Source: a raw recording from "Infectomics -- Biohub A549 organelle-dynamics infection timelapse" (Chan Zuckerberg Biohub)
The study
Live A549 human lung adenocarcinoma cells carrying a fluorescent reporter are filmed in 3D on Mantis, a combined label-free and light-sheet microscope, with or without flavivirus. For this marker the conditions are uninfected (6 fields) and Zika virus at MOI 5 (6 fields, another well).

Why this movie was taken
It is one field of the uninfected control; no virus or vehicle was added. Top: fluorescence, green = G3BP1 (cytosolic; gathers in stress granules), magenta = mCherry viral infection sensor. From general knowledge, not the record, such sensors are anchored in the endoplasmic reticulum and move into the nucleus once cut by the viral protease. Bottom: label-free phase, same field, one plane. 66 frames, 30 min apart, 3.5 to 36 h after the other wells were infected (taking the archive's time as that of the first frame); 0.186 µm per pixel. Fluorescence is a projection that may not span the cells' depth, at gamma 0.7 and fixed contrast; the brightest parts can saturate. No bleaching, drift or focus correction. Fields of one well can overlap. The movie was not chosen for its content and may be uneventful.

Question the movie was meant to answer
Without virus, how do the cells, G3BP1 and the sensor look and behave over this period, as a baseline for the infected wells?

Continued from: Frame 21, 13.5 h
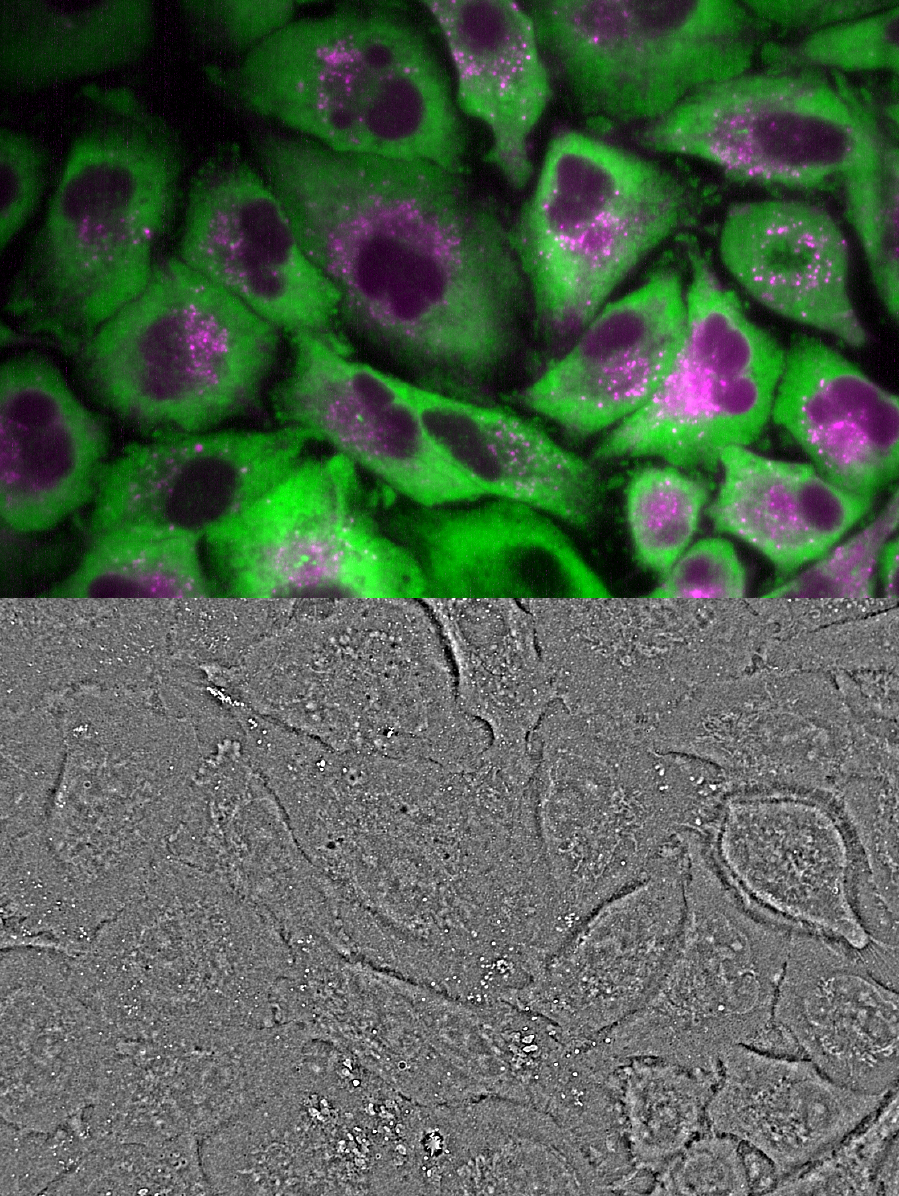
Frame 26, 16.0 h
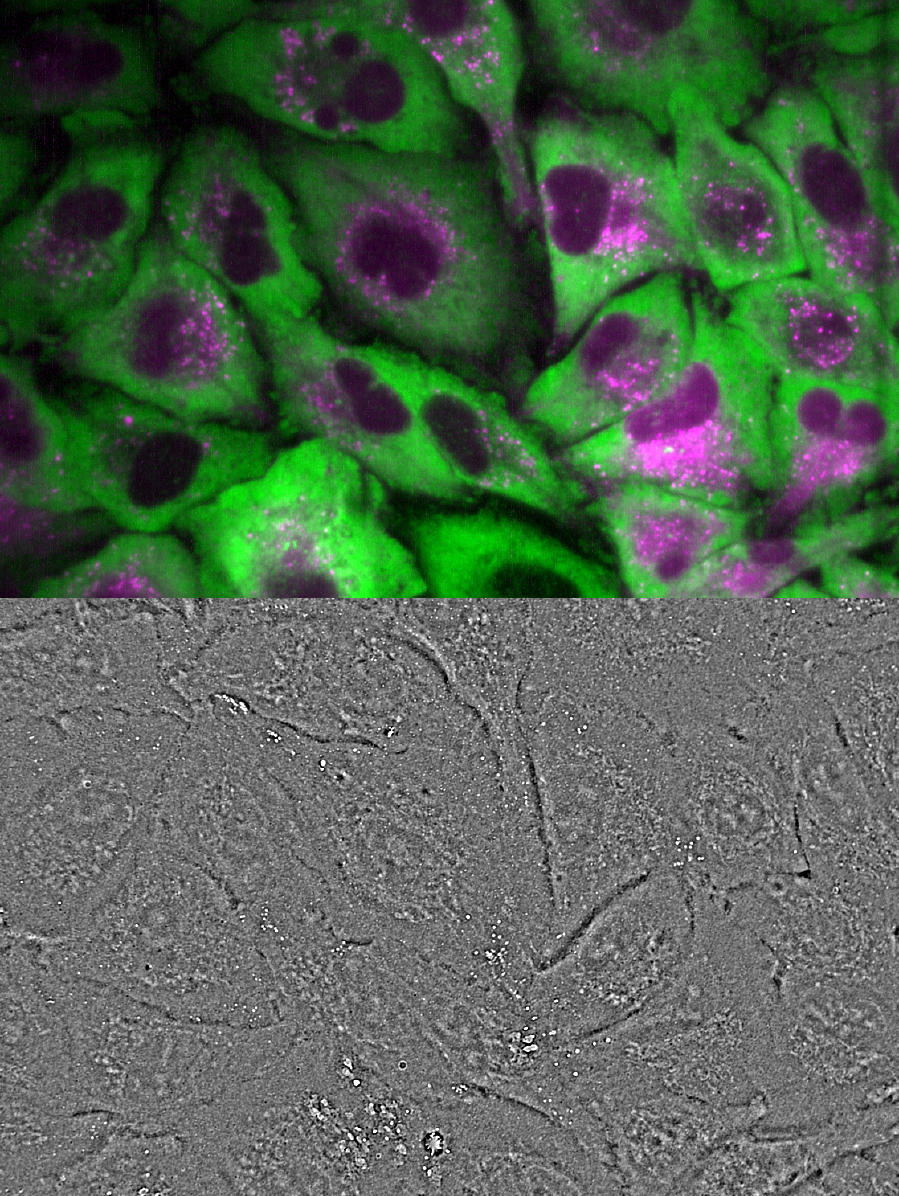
The prometaphase cell completes mitosis, and its daughters return to interphase as the sheet closes around them. By 14.0 h it has split in two, one daughter still round and the other already flatter. Both respread by 15.0 h with G3BP1-excluding nuclei. The rounder one first shows few sensor puncta, then more as it flattens, again favouring limited imaging depth over unequal sharing. In its sister, puncta ring and overlie the nucleus.

At the field's upper corner, a large flat cell rounds at 14.5 h with retraction fibres spread around it, and by 15.0 h a smaller cell with an irregular nucleus is respreading there. This is probably another mitosis with one daughter out of view.

The strongest sensor cell's daughters diverge in nuclear shape. One nucleus fuses its lobes into a smooth oval by 14.5 h, then bends around the puncta mass by 16.0 h, while its sister's stays bilobed. Expansion of the envelope and chromatin after mitosis could smooth the lobes, and pressure from the crowded centrosomal region could cause the bend. Their mCherry haze evenly fills sharp nuclear outlines about 3.5 h after division, which weakens the out-of-focus explanation. It also matches the mother's interphase level, so a nuclear level set by high expression is likely.

The small cells below also spread, closing gaps. G3BP1 stays diffuse.

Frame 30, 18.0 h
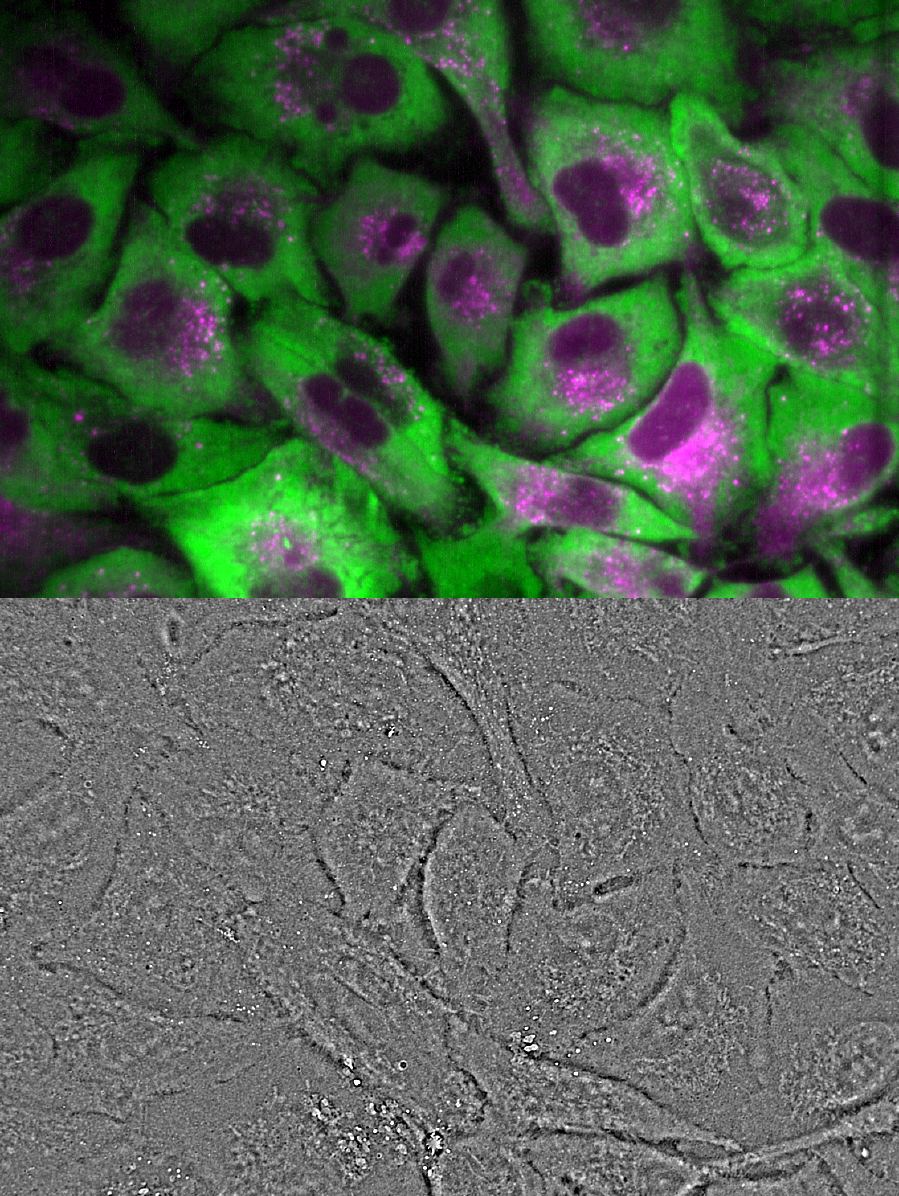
The large, flat, low-G3BP1 cell mid-sheet completes mitosis within about an hour. Its nucleus is intact at 17.0 h; by 17.5 h the cell is a sphere in a cleared space, with puncta around a dark ring, probably chromosomes seen along the spindle axis. By 18.0 h two daughters are spreading, with small G3BP1-excluding nuclei and puncta clustered alongside. Both keep the mother's low G3BP1, so the difference between cells is partly expression level. No stress granules appear.

The space left by rounding draws neighbours in: the rounder cell beside the strongest sensor daughter broadens, and a small cell below elongates. Two paired cells slide together until their nuclei lie side by side; G3BP1 haze over one nucleus probably reflects overlap of the other's cytosol, not nuclear entry.

In the strongest sensor cell's daughters, the bent nucleus straightens and the bilobed one becomes a single oval, so the lobing was transient. Both remain mCherry-hazy over five hours after division, favouring stable, expression-linked nuclear signal over brief trapping alone.

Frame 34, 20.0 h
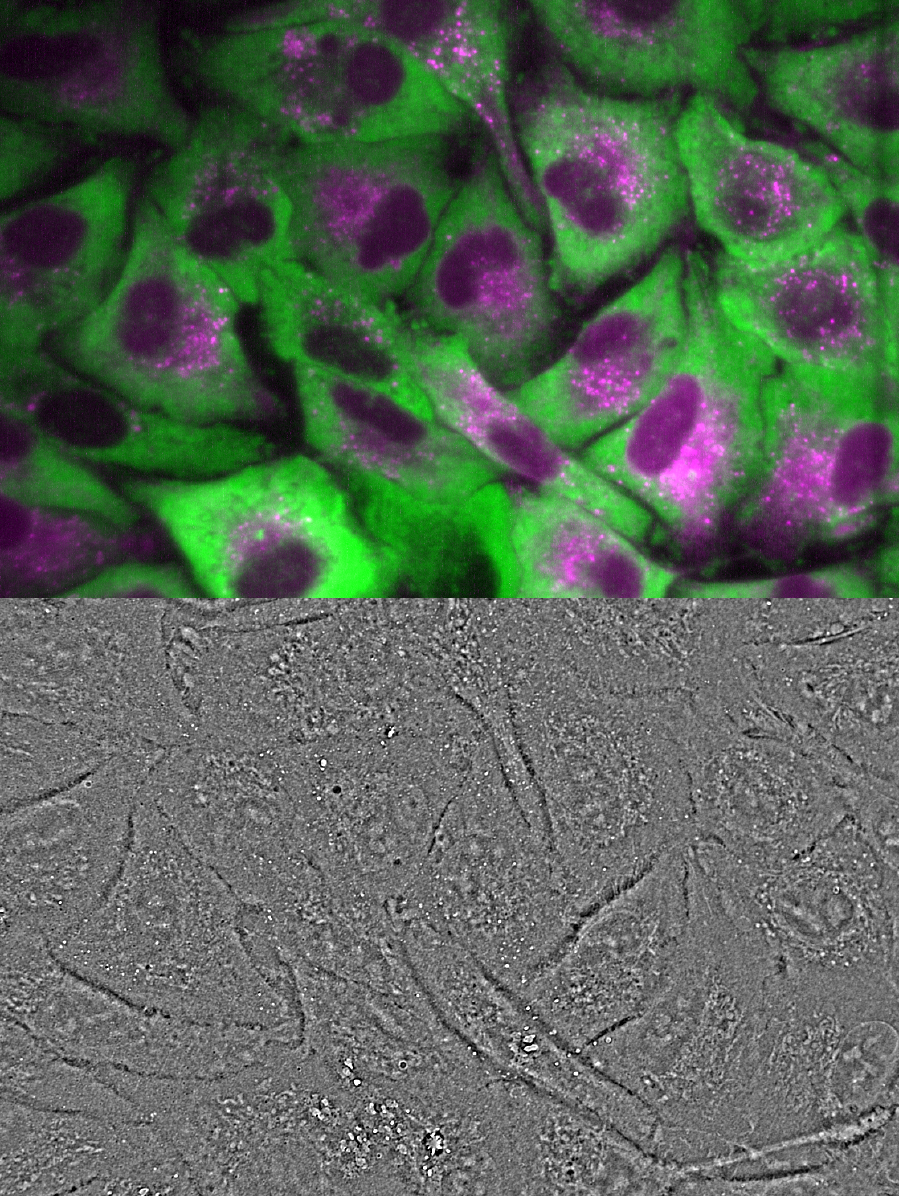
The low-G3BP1 cell's daughters rebuild interphase nuclei and spread against each other, closing most of the space left by mitosis. Their small nuclei enlarge fastest by 19.0 h, then change little, probably as chromatin decondenses and nuclear import resumes. Both become lobed, with sensor puncta gathered beside or within the indentation, like the lobed nuclei after earlier divisions. Neither gains mCherry beyond its neighbours, so division alone does not reliably raise the nuclear sensor signal. A small mCherry rise at 18.5 h affects all cells and bare substrate at once, so it is a change in recorded background, not sensor release.

Below them, an elongated cell extends a ragged leading edge into the remaining gap from 18.5 h. Its nucleus trails the puncta, consistent with a polarised migrating cell, although its centrosome is unmarked.

The paired cells' nuclei separate, and G3BP1 retreats from over the upper one, supporting overlap rather than nuclear entry. By 20.0 h their other side has opened a gap from a neighbour, so contacts remain dynamic. G3BP1 forms no obvious granules, and the strongest sensor daughters keep their nuclear haze.

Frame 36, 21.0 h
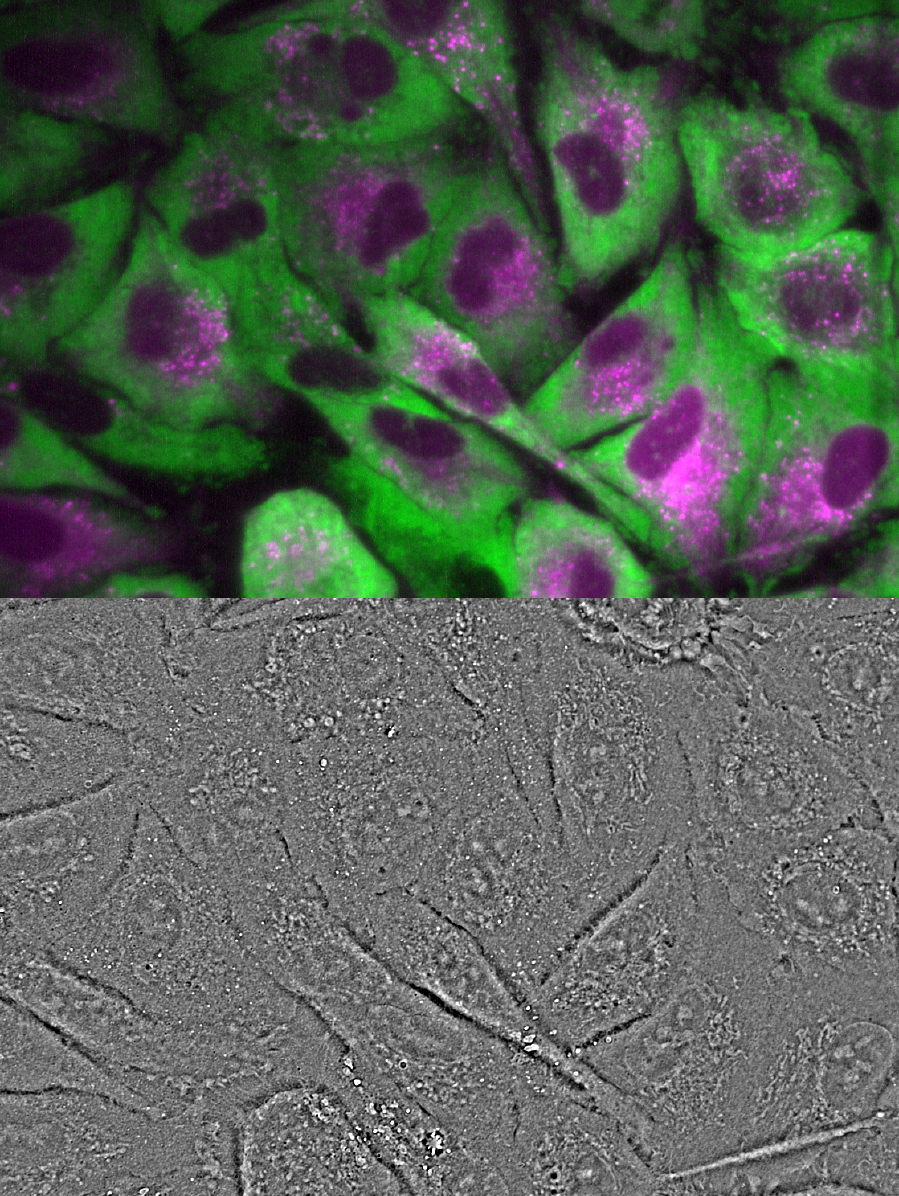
The brightest G3BP1 cell probably enters mitosis, while the elongated migrating cell pulls its body forward. The bright cell is still flat with a clear nucleus at 20.5 h. By 21.0 h it has become a compact dome, leaving substrate exposed beside it, and G3BP1 and sensor puncta occupy the former nuclear area, consistent with envelope breakdown. Its smooth, intact outline argues against death, but division must confirm this. Before rounding, it holds one small G3BP1-bright spot beside the nucleus. A lone spot of unknown identity is not a stress-granule response.

At the upper edge, another cell draws in by 21.0 h, leaving fine fibres, perhaps also rounding for mitosis.

In the elongated cell, the nucleus advances behind the puncta as the rear narrows to a tail, supporting polarised migration. Beside it, a cleft opens along the paired cells. The upper pair member's nucleus now excludes G3BP1 sharply, again favouring overlap for its earlier haze.

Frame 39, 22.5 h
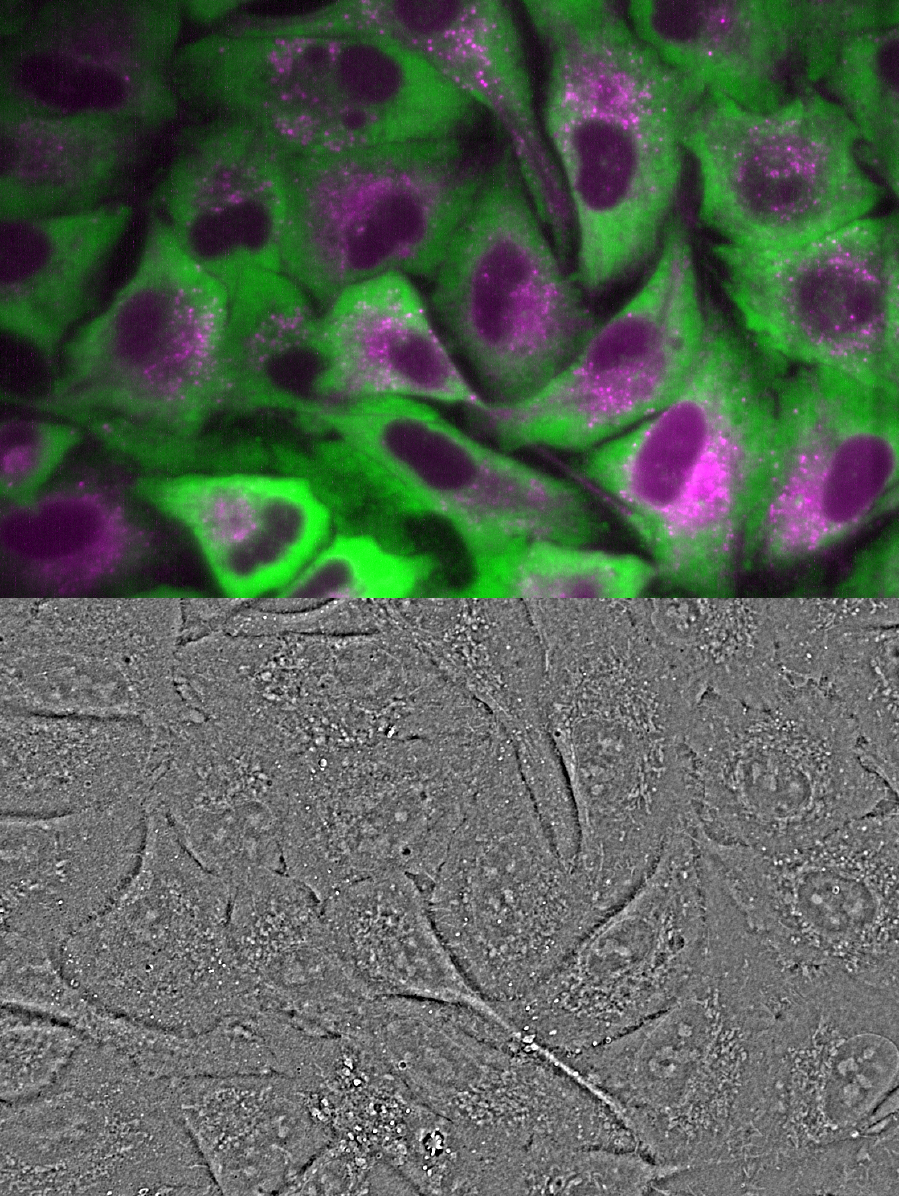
The brightest G3BP1 cell completes mitosis, which confirms that its rounding was not death. By 21.5 h it is rough and blebbing, apparently dividing. By 22.0 h two smooth-edged daughters with nuclei that exclude G3BP1 are spreading. The daughter fully in view has a C-shaped nucleus cupped around its sensor puncta, as in earlier daughters, probably because chromatin re-formed around the centrosomal region. That nucleus stays dark in mCherry, so strong G3BP1 signal and recent division do not together mimic sensor activation. G3BP1 brightens as the daughters flatten, probably because more cytosol lies within the imaged depth. No granules appear, though saturation could hide small ones.

Two edge cells probably divide too. At the upper edge, the cell that drew in at 21.0 h is by 21.5 h replaced by a flat, smooth-edged cell with a clear nucleus. At the side of the field, another cell withdraws its pointed end and is round by 22.0 h; a small cell respreads there by 22.5 h. Their sisters are not in view.

The elongated cell broadens at its front while its rear thins to a strand, consistent with a tail still adherent. The paired cells' nuclei move apart, and the lower one loses its notch by 22.0 h, becoming a smooth oval. A thin lamella fills much of the gap beside them.

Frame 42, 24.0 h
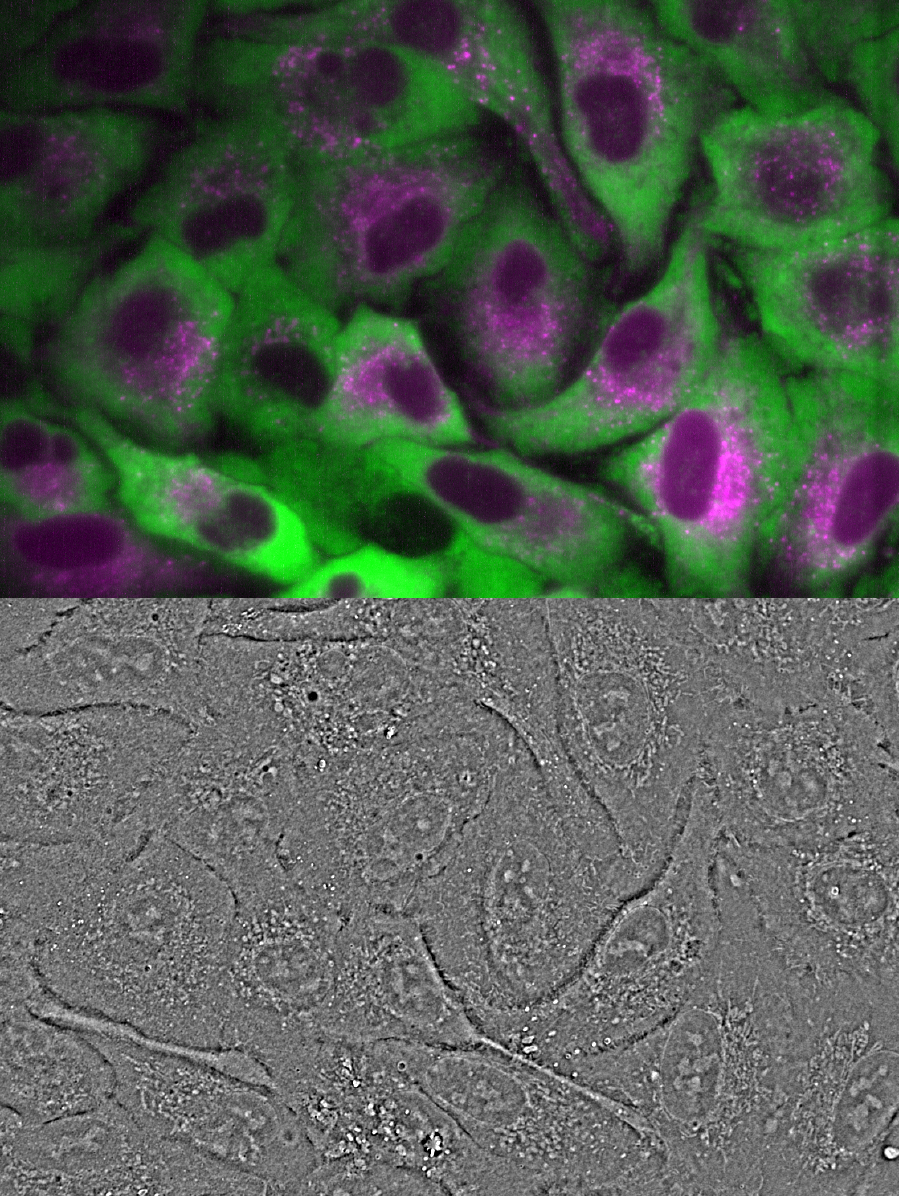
No cell enters mitosis in this interval; the culture reorganises in interphase. In the fully visible daughter of the brightest G3BP1 cell, the C-shaped nucleus closes into a compact oval by 23.5 h, with sensor puncta beside it as the cell body elongates and sends a tapered process along its neighbours. This again fits a transient post-mitotic shape, smoothed as chromatin and envelope expand.

In the large central cell, puncta shift from beside the nucleus to its lower end. Its nucleus seems to shorten, but phase still shows an elongated outline, so puncta and cytosol probably overlie it. Nearby, the granule-rich cell's nucleus comes fully into view as its G3BP1-containing cytoplasm covers the gap.

That nucleus is almost free of mCherry and its cell has few puncta, whereas the strongest sensor daughters still have hazy nuclei over 11 h after division. This supports an expression-linked baseline over brief trapping. G3BP1 forms no clear granules.

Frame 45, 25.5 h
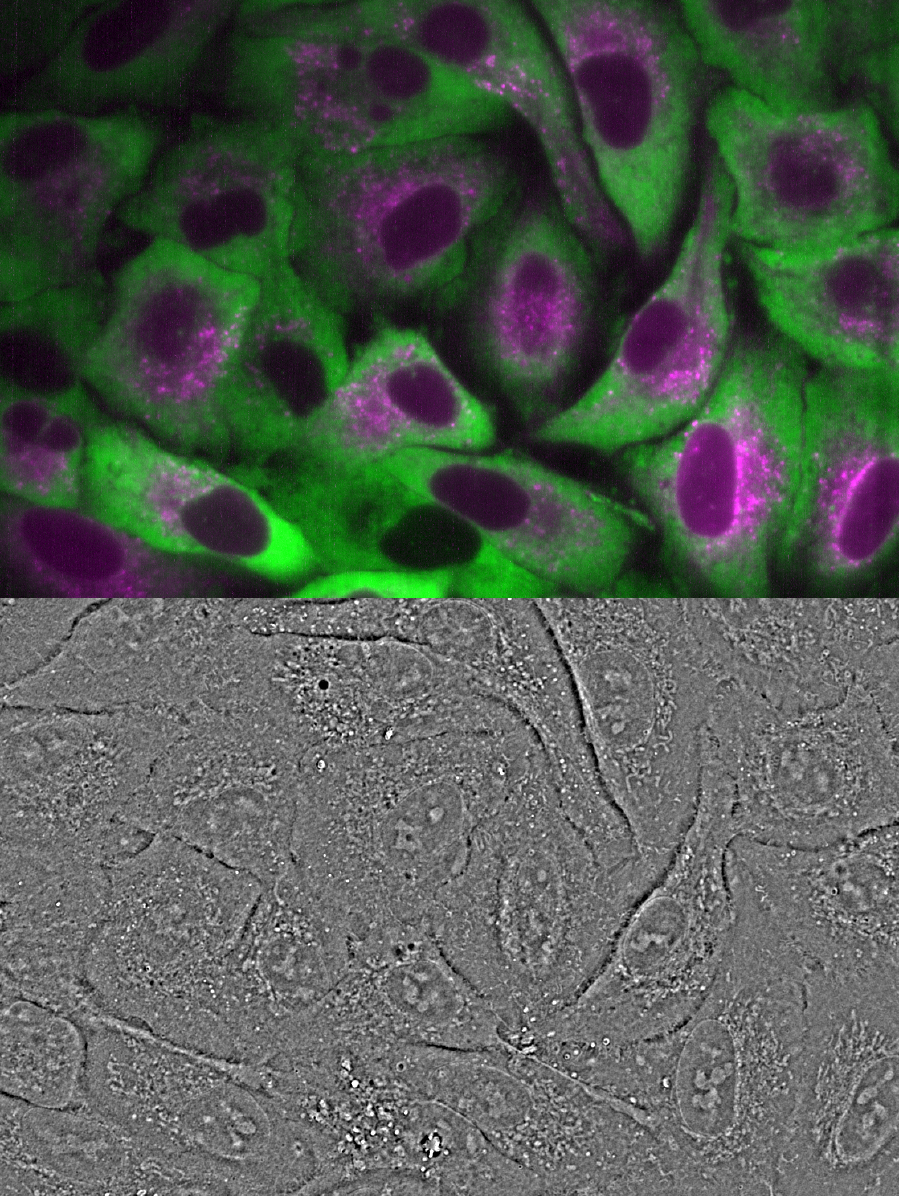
No cell divides between 24.0 and 25.5 h; interphase cells keep reshaping their contacts and interiors. The spindle-shaped cell right of the large central cell withdraws the arm that curved beneath it and keeps a long tapered process at its other end. Its puncta move from below the nucleus to its far flank, as if its polarity is shifting, and substrate opens where its arm met its neighbours.

In the large central cell, puncta and cytosol spread over the lower nucleus by 25.0 h, while phase still outlines the whole elongated nucleus. This strengthens the overlap explanation: mCherry apparently inside a nucleus can lie above or below it.

The nucleus of the brightest G3BP1 daughter grows into a larger, clearer oval, consistent with continued post-mitotic expansion and cell flattening. A neighbour's nucleus instead becomes notched without dividing, so notching alone does not mark recent mitosis.

The strongest sensor daughters keep hazy nuclei about 13 h after division. G3BP1 flecks at one cell's free margin probably mark ruffles; the cytoplasm shows no clear stress granules. Typical G3BP1 signal has fallen by about a third since 20 h and mCherry has dimmed with it; other fields, including another well, fade on the same schedule, so this is an imaging trend and not loss of reporter protein.

